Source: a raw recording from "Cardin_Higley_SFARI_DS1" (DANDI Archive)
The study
MeCP2 regulates gene expression; its loss causes Rett syndrome and its excess MECP2 duplication syndrome. The authors used widefield calcium imaging of neocortex in awake, head-fixed mice to compare large-scale activity in control, MeCP2 knock-down and MeCP2 overexpression animals (CRISPR study).

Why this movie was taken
It is one of many recordings, from a control male (mouse 101), not chosen for its content. No stimulus is listed. Both hemispheres of dorsal neocortex are seen from above; the view may be rotated or mirrored. GCaMP (470 nm excitation) brightens with pooled neural activity; the authors corrected for blood flow. Left: fluorescence, fixed contrast, gamma 0.7. Right: dF/F against each pixel's clip mean, -3.5% (black) to +8.3% (white), smoothed, dim and noisy pixels damped. Midline and rear-vein changes are likely residual blood signal; mottling is noise. 200 frames, 0 to 59.7 s, 0.3 s apart (three 10 Hz frames averaged); every 4th line used, enlarged by interpolation. No motion or bleaching correction by the clip makers; spatial scale not recorded. Wheel running (2 s means): about 12-20 s (peak 34 cm/s at 16-18 s), 22-26 s, 38-40 s and weakly 54-56 s. Face movement was higher at about 8-26, 36-40 and 54-56 s.

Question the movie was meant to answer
How does activity across the dorsal cortex vary over time and between regions, and does it relate to running or face movement?

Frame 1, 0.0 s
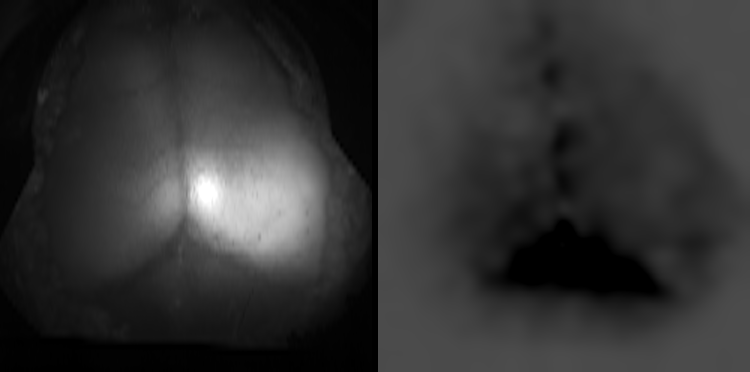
The dorsal neocortex of an awake mouse lies in view, its two hemispheres divided by the midline sinus and parting at the rear around midbrain and large veins. From other work, motor areas lie frontally, somatosensory areas laterally, and retrosplenial and visual areas toward the back. Local circuits, long-range and callosal axons, and thalamic input couple these areas, while cholinergic and noradrenergic input shifts their excitability with arousal. Calcium enters neurons as they fire, so GCaMP reports pooled activity of cell bodies, dendrites and axons, with a lag and without resolving single cells. The recording asks how this control animal's cortex varies with spontaneous running and face movement.

At present the mouse is not running and its face is relatively still, and the cortex is in a low-activity state: both hemispheres sit slightly below their own clip average, with no area standing out as active. The much brighter raw fluorescence in the posterior half of one hemisphere has no matching dF/F rise, so it probably reflects stronger indicator expression or uneven illumination rather than firing. The deep drop behind the hemispheres and the dark patches along the midline follow large vessels, and are more likely residual blood signal than neuronal silence.

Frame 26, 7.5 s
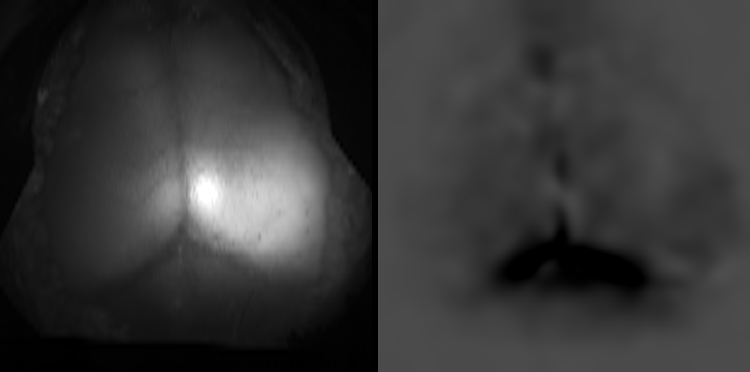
The cortex stays in its quiet state but does not hold perfectly still. Twice it flickers, at 1.5 s and 3.6 s: within a single 0.3 s step both hemispheres rise together from about 1% below the clip average to about 0.5 to 1% above it, most strongly along the midline, and by the next step they are back below average. A gentler lift just reaches average at 4.8 to 5.1 s, and then the cortex sinks to about 1 to 1.5% below. The mouse is not running and its listed face movement is low. Resting mice in other work make whisker twitches shorter than 0.5 s (PMC10238096), which 2 s averages would hide, so a twitch with a brief arousal volley is a plausible cause that this movie cannot test.

The dark signal over the rear veins lightens sharply in the same two steps and then returns, and both flickers vanish faster than many GCaMP variants clear. A blood change or movement therefore probably supplies much of them, especially along the midline. By 7.5 s no cortical area stands out, leaving a low baseline before running begins.

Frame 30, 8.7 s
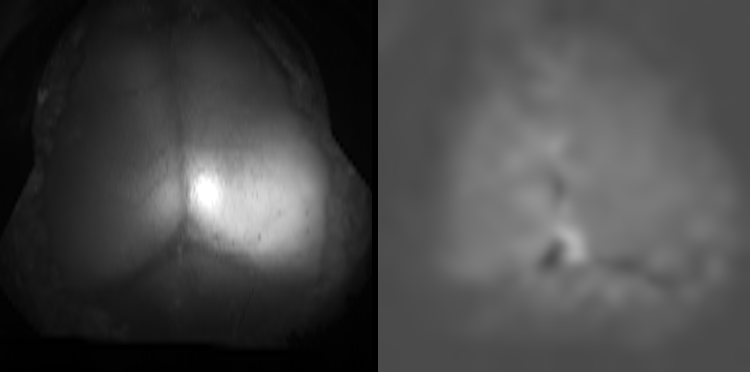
The whole dorsal cortex rises together out of its quiet state, about when face movement picks up (near 8 s) and several seconds before running. At 8.1 s both hemispheres are still just below their clip average. By 8.4 s cortex on both sides of the midline is about 1 to 2% above it, and by 8.7 s the rise reaches the lateral and posterior margins, roughly +2% in middle and posterior cortex and a little over +1% frontally and laterally. In other work, face movement and arousal accompany activity in cholinergic and noradrenergic axons across the dorsal cortex (PMC10238096), and whisker and motor signals add to it. That probably applies here, although the 2 s behavioural averages cannot show which came first.

The dark signal over the rear veins collapses as the cortex first rises, so blood or movement may inflate the rise. The adjoining bright and dark patches at the rear midline suggest a slight brain or vessel shift, not local firing. The spread across cortex far from these vessels still favours a real neural component.

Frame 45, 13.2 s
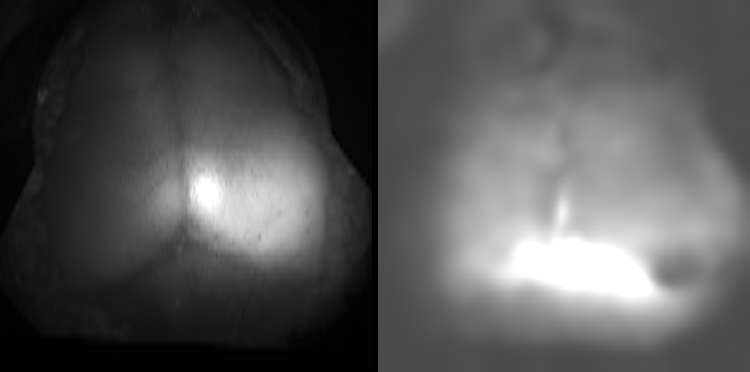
The cortex enters a much stronger active state as running begins, after a dip. The rise at 8.7 s was brief: by 9.6 s both hemispheres are back near their clip average. Middle and posterior cortex then hover there while frontal cortex beside the midline sinks further, reaching its lowest, about 2 to 3% below, at 11.7 to 12.0 s. Face movement stays high throughout, so face movement alone does not hold the cortex up.

Between 12.0 and 13.2 s, around running onset, the rise runs as a gradient from back to front on both sides: posterior cortex reaches about +5%, middle cortex about +4%, and frontal cortex only about +0.5 to 2%. In other widefield work, spontaneous walking begins with increases across the dorsal cortex (PMC10120783), and arousal systems and sensory feedback probably contribute here. Areas need not respond alike, since voltage imaging found running depolarises limb motor cortex but hyperpolarises barrel cortex (PMC5883328).

The saturated band along the rear veins, with a dark patch at its lateral end, more likely reflects blood or brain movement than firing, and may inflate the nearby posterior rise.

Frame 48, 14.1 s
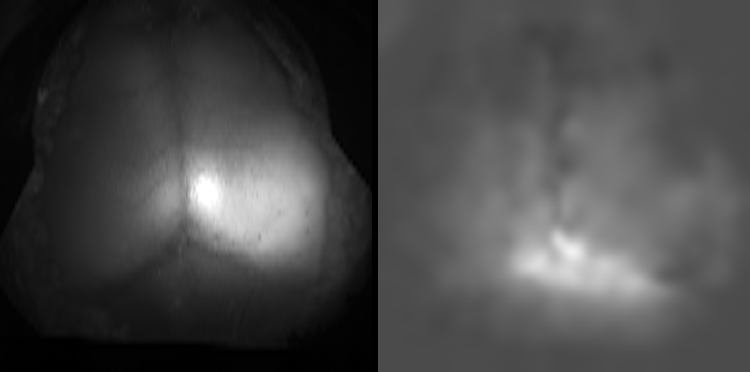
The cortex-wide activation peaks and then largely collapses while the mouse is still running, so the active state in my last note was a surge lasting about two seconds rather than a sustained level. At 13.5 s frontal cortex joins at about +2 to 3.5%, and middle and posterior cortex reach roughly +4 to 5.5%. By 14.1 s middle and posterior cortex retain only about +1.5 to 2%, and frontal cortex near the midline is back at about average.

Running speed is still building toward its 16 to 18 s peak, so from moment to moment activity does not simply follow speed. A brief arousal or motor-onset volley, then inhibition or adaptation, could explain this; in other work, activation at the start of spontaneous walking diminishes once walking is steady (PMC10120783).

The signal over the rear veins fades in the same 0.6 s, and the midline sinus flips from bright to slightly dark. Blood or brain movement therefore probably shaped part of both the rise and the fall.

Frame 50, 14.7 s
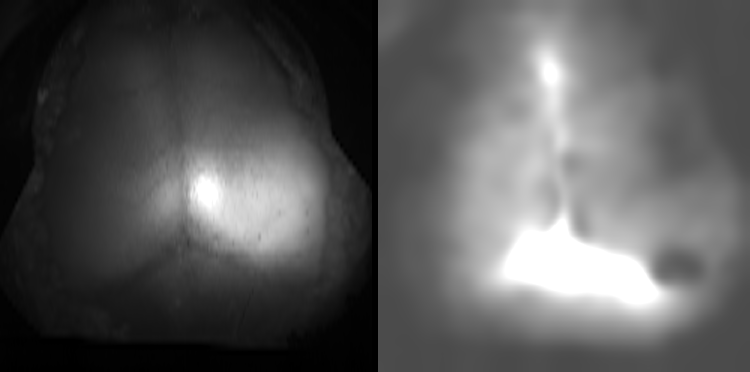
The cortex rebounds into a second cortex-wide surge while the mouse keeps running, so the collapse at 14.1 s was a short trough between surges, which weakens my suggestion of adaptation to continued running. Within 0.6 s middle and posterior cortex climb on both sides from about +2% to roughly +3.5 to 5%, and frontal cortex beside the midline reaches about +3%, while the lateral part of the strongly fluorescent hemisphere lags near +2%. Repeated volleys of arousal-related or movement-related input shared by both hemispheres could produce this waxing and waning. Callosal coupling is a less likely synchroniser here, because between barrel cortices it weakens during whisking (PMC8253780). The 2 s behavioural averages cannot link the surges to individual strides or whisker bouts.

The midline sinus brightens and the rear veins saturate in step, with a sharp dark patch at their lateral end. In other mice, locomotion quickly lowers haemoglobin in the large draining veins (PMC11931294), which would absorb less light; such a change, or brain movement, probably inflates this surge. The larger rise in the hemisphere with weaker raw fluorescence may reflect such contamination over a low baseline, so it is poor evidence of lateralised firing.

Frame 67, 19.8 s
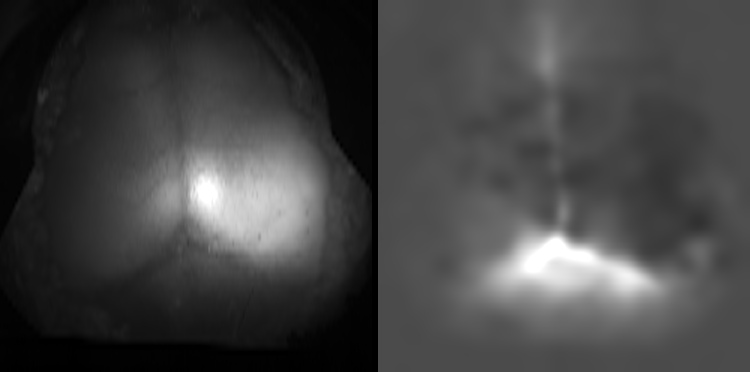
The cortex holds a strong active state through the fastest running, then drops out of it as the bout ends. The rise at 14.7 s began a plateau of at least four seconds, so "surge" understated it: from 15.6 to 18.9 s middle and posterior cortex of the weakly fluorescent hemisphere stay at about +5 to 7%, most of the other hemisphere at about +2.5 to 4%, and its lateral part at only +1 to 2%. The highest 2 s mean coincides with the fastest running, at 16 to 18 s. Between 18.9 and 19.8 s both hemispheres fall to about average.

Over 18 to 20 s running speed halves while face movement stays high, so the fall fits the slowing better, although 2 s averages cannot order the two. Loss of locomotor drive and sensory feedback could cause it; GCaMP's lag means firing probably fell slightly earlier.

The midline and rear veins are saturated during the plateau and then fade, so blood or movement probably inflated it, including the excess in the weakly fluorescent hemisphere. The rear veins nevertheless stay well above average as the cortex reaches its average, so the cortical signal is not simply a copy of theirs.

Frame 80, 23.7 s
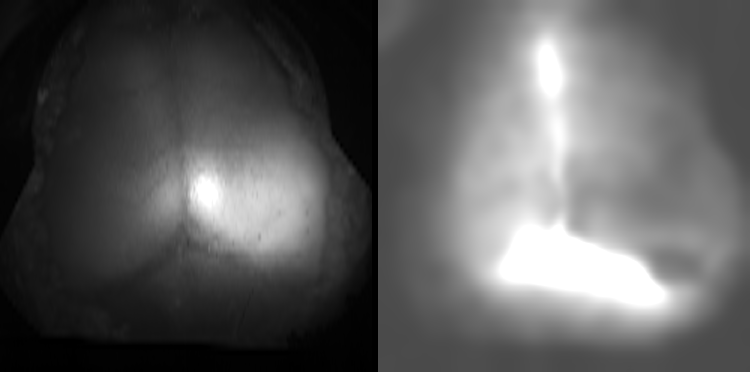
The cortex returns to a resting level between running bouts, then reactivates as the next bout begins. By 21.6 s both hemispheres lie about 1 to 2% below average, lowest in the strongly fluorescent one. This is about as low as the dimmest moments of the opening quiet, and the strong first run raises the average itself, so the trough does not require lingering inhibition. Running has stopped and face movement has dropped to little above its opening level, so withdrawal of either drive could account for it. From 21.6 to 22.2 s the strongly fluorescent hemisphere edges up while the rear veins are still fading, so this part of the change is unlikely to be copied from the blood signal.

Between 22.5 and 23.7 s, as running and face movement resume, both hemispheres climb together from below average to about +2 to 5.5%. This second pairing of running with cortex-wide activation fits renewed arousal and sensory feedback, though the 2 s averages cannot order them. The midline and rear veins surge too, the latter saturating, so the size is uncertain; the strongly fluorescent hemisphere's smaller rise, about +2 to 4%, is probably the safer estimate.

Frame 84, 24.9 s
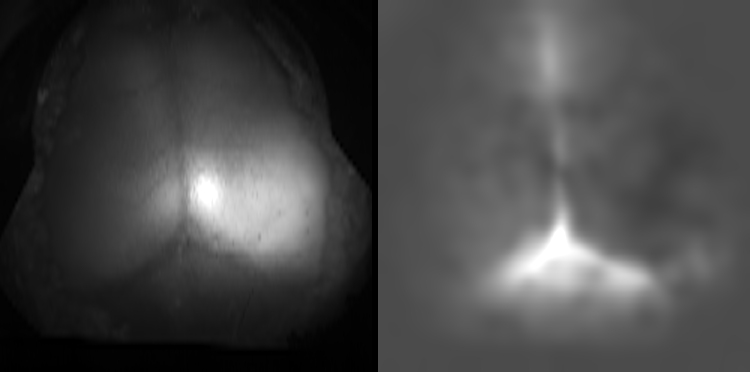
The cortex holds its second running-related activation only briefly, then drops out of it abruptly. Both hemispheres stay at roughly +2 to 5% until 24.3 s, lose most of that by 24.6 s, and by 24.9 s lie near their clip average, with lateral parts of the strongly fluorescent hemisphere slightly below it. Running and face movement are listed until about 26 s, so the drop resembles the trough at 14.1 s. A pause in arousal or movement drive, or recruited inhibition, could cause it, but the mouse may also have slowed within the 2 s average.

Most of the fall takes only about 0.3 s on both sides. Common GCaMP variants often clear more slowly after firing stops, so a sudden change in brain position or blood signal probably contributes. The midline and rear veins fade in the same step, although the rear veins remain well above average as the cortex reaches baseline, so the two signals still differ.

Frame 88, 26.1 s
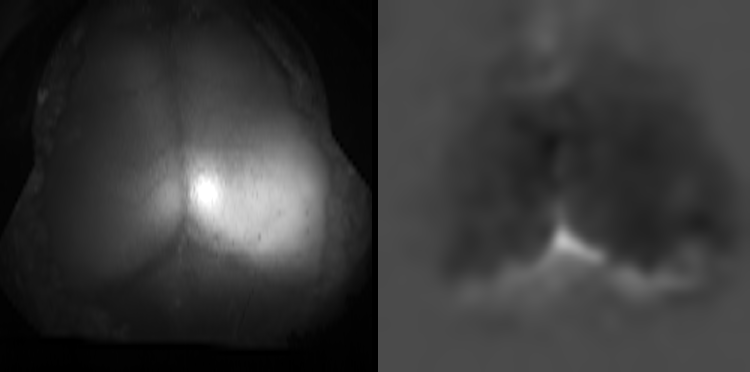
The cortex leaves its second active state and returns to its resting level as running ends, so the drop at 24.9 s looks like the start of this shutdown rather than a brief dip like the one at 14.1 s. Both hemispheres hover near their clip average until 25.5 s. Activity is falling by 25.8 s, most clearly beside the midline in the weakly fluorescent hemisphere, and by 26.1 s most of both hemispheres lies about 1 to 1.6% below average, while the frontmost cortex changes little.

This second pairing of a run's end with a cortex-wide fall fits loss of locomotor and arousal drive. The level reached is like that of the opening quiet and of the gap between the runs, so it need not mean added inhibition. The listed face movement drops at about the same time as running, as it did after the first run, so the two cannot be separated.

The rear veins shrink and fade through 25.8 s, then partly brighten as the cortex falls further, so this last step is not a copy of their signal, although residual blood effects may still deepen it.

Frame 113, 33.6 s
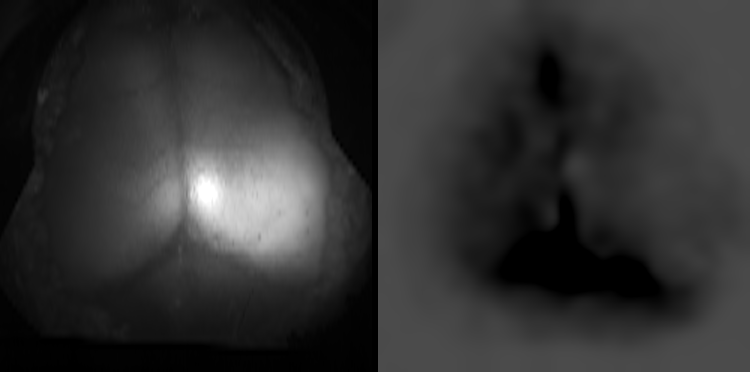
The cortex stays in a resting state after the second run, fluctuating between about 0.5 and 2.5% below average, with no surge visible while the mouse is still and its face relatively calm. A lift at 27.3 s, to just under 1% below average, is gone by 27.9 s. The cortex then falls to 2 to 2.5% below at 28.8 to 29.1 s, lower than just after the run, so an undershoot that wears off does not describe it. It lifts again near 30 s and reaches about 0.5% below at 32.7 to 33.3 s, before falling abruptly by about 1% or more in both hemispheres at 33.6 s. The absence of surges supports the link between large activations and movement, though it cannot separate running from face movement.

The rear veins lose their brightness in steps, most sharply between 28.5 and 29.1 s, and reach the display floor repeatedly from then on. The cortex dips in many of the same steps, so blood or brain position probably deepens its lows. The veins' net fall fits venous blood refilling after exertion, although the steps are faster than slow vessel-tone changes would predict. The weakly fluorescent hemisphere dips furthest, probably through contamination rather than lateralised silence.

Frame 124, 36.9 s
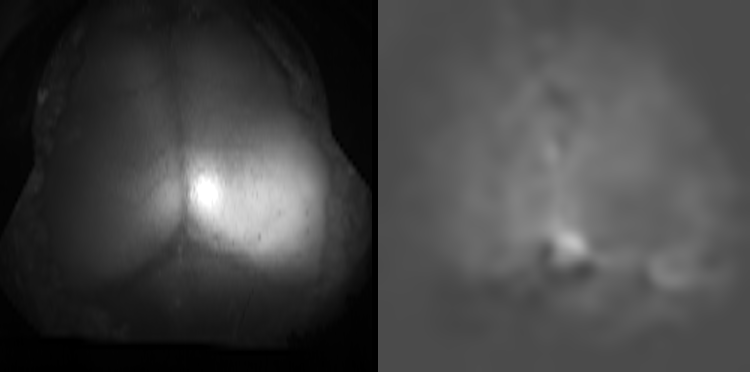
The cortex leaves its prolonged quiet and activates across both hemispheres, about when face movement picks up (near 36 s) and before the listed running at 38 s. Until 36.3 s most of it stays roughly 1 to 2% below average, apart from a brief lift toward average at 35.7 s; by 36.9 s nearly all dorsal cortex is about +1 to 1.5%, with no area clearly leading.

This repeats the pattern at 8.7 s. Although face movement alone did not sustain activity earlier, its onset may mark an arousal shift that recruits the whole cortex, perhaps through neuromodulator release and whisker-related input. Preparation to run could also contribute, and the 2 s averages cannot separate these.

The rear-vein signal jumps from below the display floor to near average in the same 0.6 s, and paired bright and dark patches return at the rear midline. A slight brain shift or blood change therefore probably enlarges the rise, though its reach into frontal and lateral cortex favours some neural contribution.

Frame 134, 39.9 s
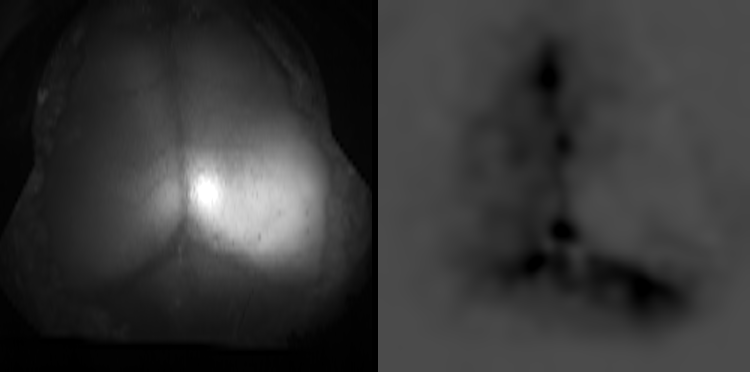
The cortex fires one brief, cortex-wide surge during the short third run, then falls back before a plateau forms. The rise at 36.9 s did not last: by 37.8 s most of both hemispheres is at or slightly below average although face movement stays high, so it was another transient, as at 8.7 s. Activity is slightly above average at 38.4 s and peaks at 38.7 to 39.0 s, at roughly +3 to 3.5% in middle and posterior cortex and about +2.5% frontally, on both sides. This third pairing with running fits a shared arousal and sensory volley; the short bout probably gave too little drive to sustain it.

Most of the surge is gone by 39.3 s, faster than many GCaMP variants clear, so brain movement or blood probably exaggerates the peak. By 39.9 s the strongly fluorescent hemisphere sits near average while the other is about 1% below, alongside dark midline and rear-vein signals, so this asymmetry is weak evidence of lateralised silence.

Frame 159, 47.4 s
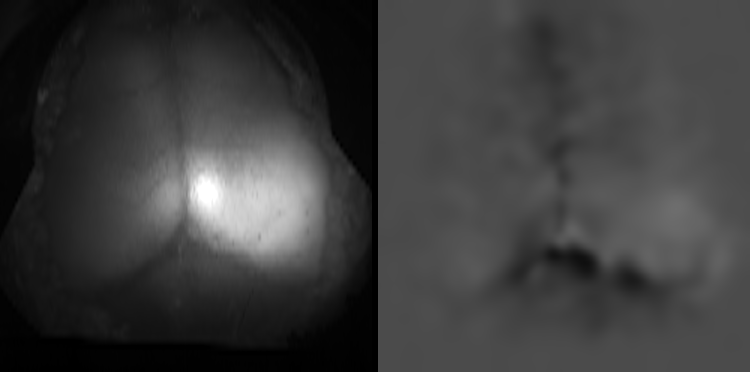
The cortex settles back into rest after the third run, then produces a small rise that for once favours one region. By 41.7 s both hemispheres lie about 2% below average, and they are nearly as low again at 45.3 to 46.2 s. Between these lows come brief lifts to about average at 42.3 and 43.5 s, when listed face movement is moderately raised (42 to 44 s), so small facial movements may accompany them. At 46.5 s both hemispheres rise to about average together within one 0.3 s step. By 46.8 s the rise holds only in middle and posterior-lateral cortex of the strongly fluorescent hemisphere, which stays near +1% until 47.4 s. No running or raised face movement is listed then, so this is probably spontaneous. The place fits visual or neighbouring association cortex, where local recurrent activity or thalamic input could favour one area. The lack of a clear partner in the other hemisphere may only reflect its weak signal.

The rear veins darken and lighten with the cortex through most of this rest, so blood or brain position probably contributes to its lows and lifts. At 46.5 s, however, the veins are still close to the display floor, which favours a neural part in the rise.

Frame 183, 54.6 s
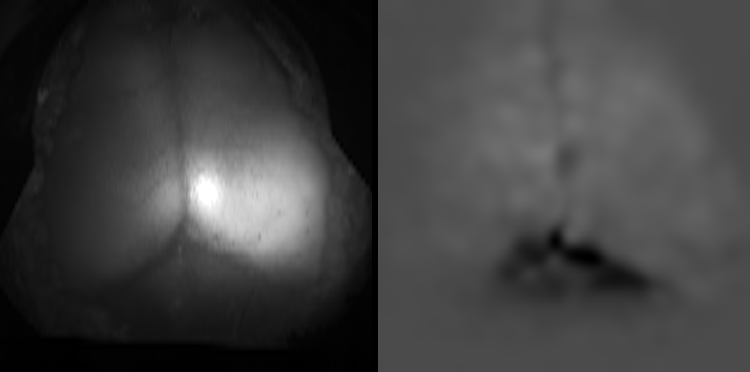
The cortex stays at rest while the mouse is still, then activates broadly as weak running and face movement begin. The posterior-lateral rise at 47.4 s is gone by 47.7 s, so it was a brief local fluctuation. After a dip at 49.2 s the cortex hovers near average until 50.4 s. From 50.7 to 53.7 s most of it lies roughly 1 to 2.5% below, apart from a momentary lift to about average at 52.8 s, and less so laterally in the strongly fluorescent hemisphere. These lows resemble those of earlier rests. Low arousal drive could cause them, but the rear veins and midline drop to the display floor and their dark signal spreads into neighbouring cortex, so blood or brain position probably exaggerates them.

The cortex is already recovering from 54.0 s, and by 54.6 s both hemispheres, including frontal cortex, reach about +0.5 to 1%. This fourth pairing with running fits a shared arousal and sensory volley. The rear veins recover only partly and stay dark, so the rise is not simply their copy. Their darkness more than 10 s after the last run weakens my exertion explanation; spontaneous changes in vessel tone are another possibility.

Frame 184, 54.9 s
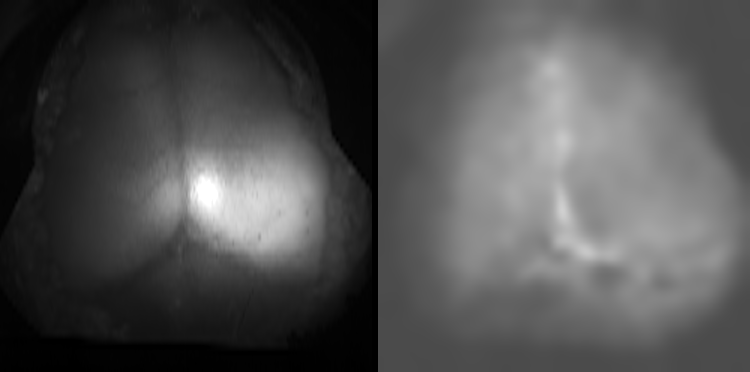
The cortex-wide activation builds sharply as the weak fourth run continues. In 0.3 s both hemispheres climb from about +0.5 to 1% to roughly +3 to 3.5%, frontal and lateral areas included, with no area clearly leading. This momentary peak matches the third run's surge although the listed running is slower, so weak running does not rule out a large response. It is a single step, however, and not the sustained level that accompanied the fastest running. A volley of arousal and sensory input at movement onset probably recruits the whole cortex together.

Much of this step is uncertain. The rear veins swing from well below average to about +3%, higher along a narrow band, and the midline brightens with them, faster than slow vessel-tone changes would predict. The narrow bright band beside darker patches suggests a brain shift. The rise also spreads past the cortical margin into tissue behind and beside the hemispheres, so scattered cortical light or a non-neuronal component probably adds to it. The smaller rise at 54.6 s, before the veins jumped, is better evidence of firing.

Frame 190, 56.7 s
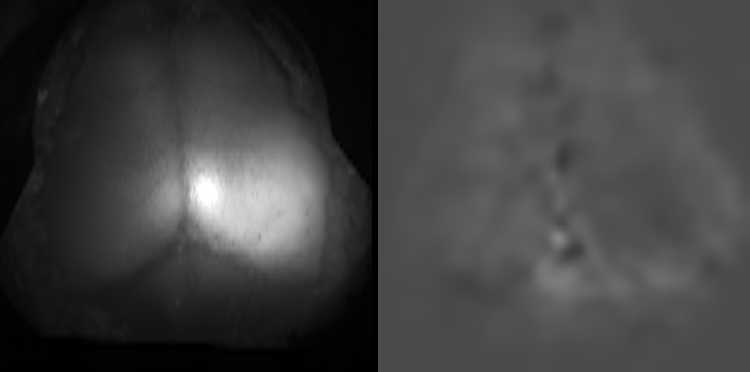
The cortex winds down from its fourth activation as the weak run and face movement end, near 56 s. Both hemispheres drop from roughly +3 to 4% to about +2% by 55.2 s, rebound briefly to about +2.5% at 55.8 s, then decline together to near average by 56.7 s. The posterior part of the strongly fluorescent hemisphere is lowest, at or just below average. Waning arousal and sensory drive probably explains the overall fall, whose last 0.9 s is gradual enough to include GCaMP clearing after firing slows. Unlike after the first two runs, no clear trough has appeared yet.

The first 0.3 s drop coincides with the rear veins flipping from bright to dark, supporting my view that brain movement or blood inflated the peak. The rebound also comes with shifting bright and dark patches at the rear midline, so it is weak evidence of a second volley. At 55.2 s, however, the cortex stays active while the rear veins fall below average, which favours a real neural component.

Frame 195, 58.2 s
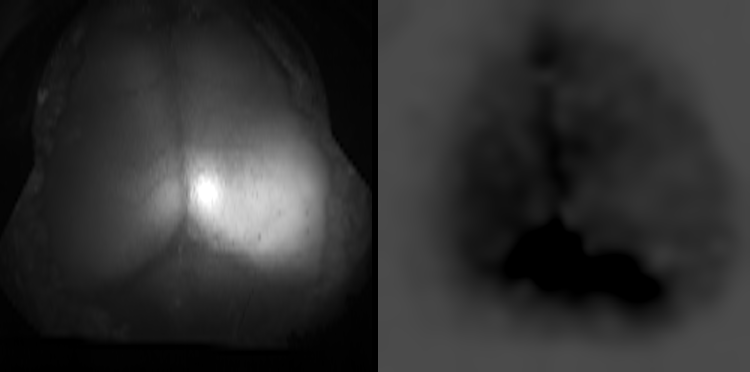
The cortex drops back to its resting level about 1 to 2 s after the fourth run ends, so the fall missing from my last note was only delayed. Both hemispheres hover near their clip average until about 57.3 s, slip about 0.5% below it by 57.6 s, then fall together through 57.9 s to roughly 1.5 to 2% below average by 58.2 s in the strongly fluorescent hemisphere and 2 to 2.5% in the other, frontal cortex included. Withdrawal of arousal and sensory drive could again cause this. The level matches the lows seen during long stillness, so it is not clearly an undershoot.

This low is weaker evidence of neuronal silence than those after the first two runs, when the rear veins stayed brighter than average. Here the veins darken first, from their midline junction at 57.0 s outward, and reach the display floor before the main cortical fall; the midline sinus darkens alongside the cortex. Changing venous blood volume or brain position therefore probably deepens the drop, especially in the weakly fluorescent hemisphere.

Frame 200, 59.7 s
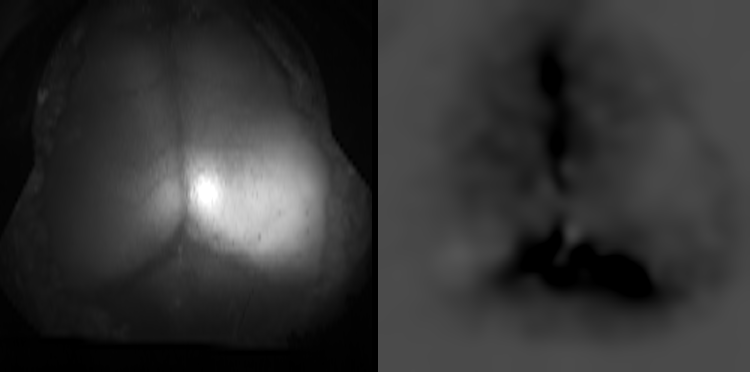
The cortex lifts briefly from its low after the fourth run and ends the clip in a quiet state, with no new surge. Both hemispheres stay roughly 1.5 to 2.5% below average until 58.8 s, then by 59.1 s most cortex is only about 0.5% below. With no running or raised face movement listed, spontaneous network input or a twitch hidden in the averages could lift activity. The dark rear-vein signal shrinks in the same 0.3 s, however, so blood or brain position probably supplies part of this step.

The lift then fades unevenly. At 59.4 s frontal cortex falls to about 2% below average while posterior cortex of the strongly fluorescent hemisphere stays near average, and by 59.7 s most cortex is again 1 to 1.5% below, least so laterally and posteriorly in that hemisphere. The midline sinus drops to the display floor with the frontal sag, so this is weak evidence of frontal silencing. Across the clip, large activations accompany movement consistently and, in 2 s averages, grow with running speed and face movement, but brief peaks and troughs within bouts follow neither.

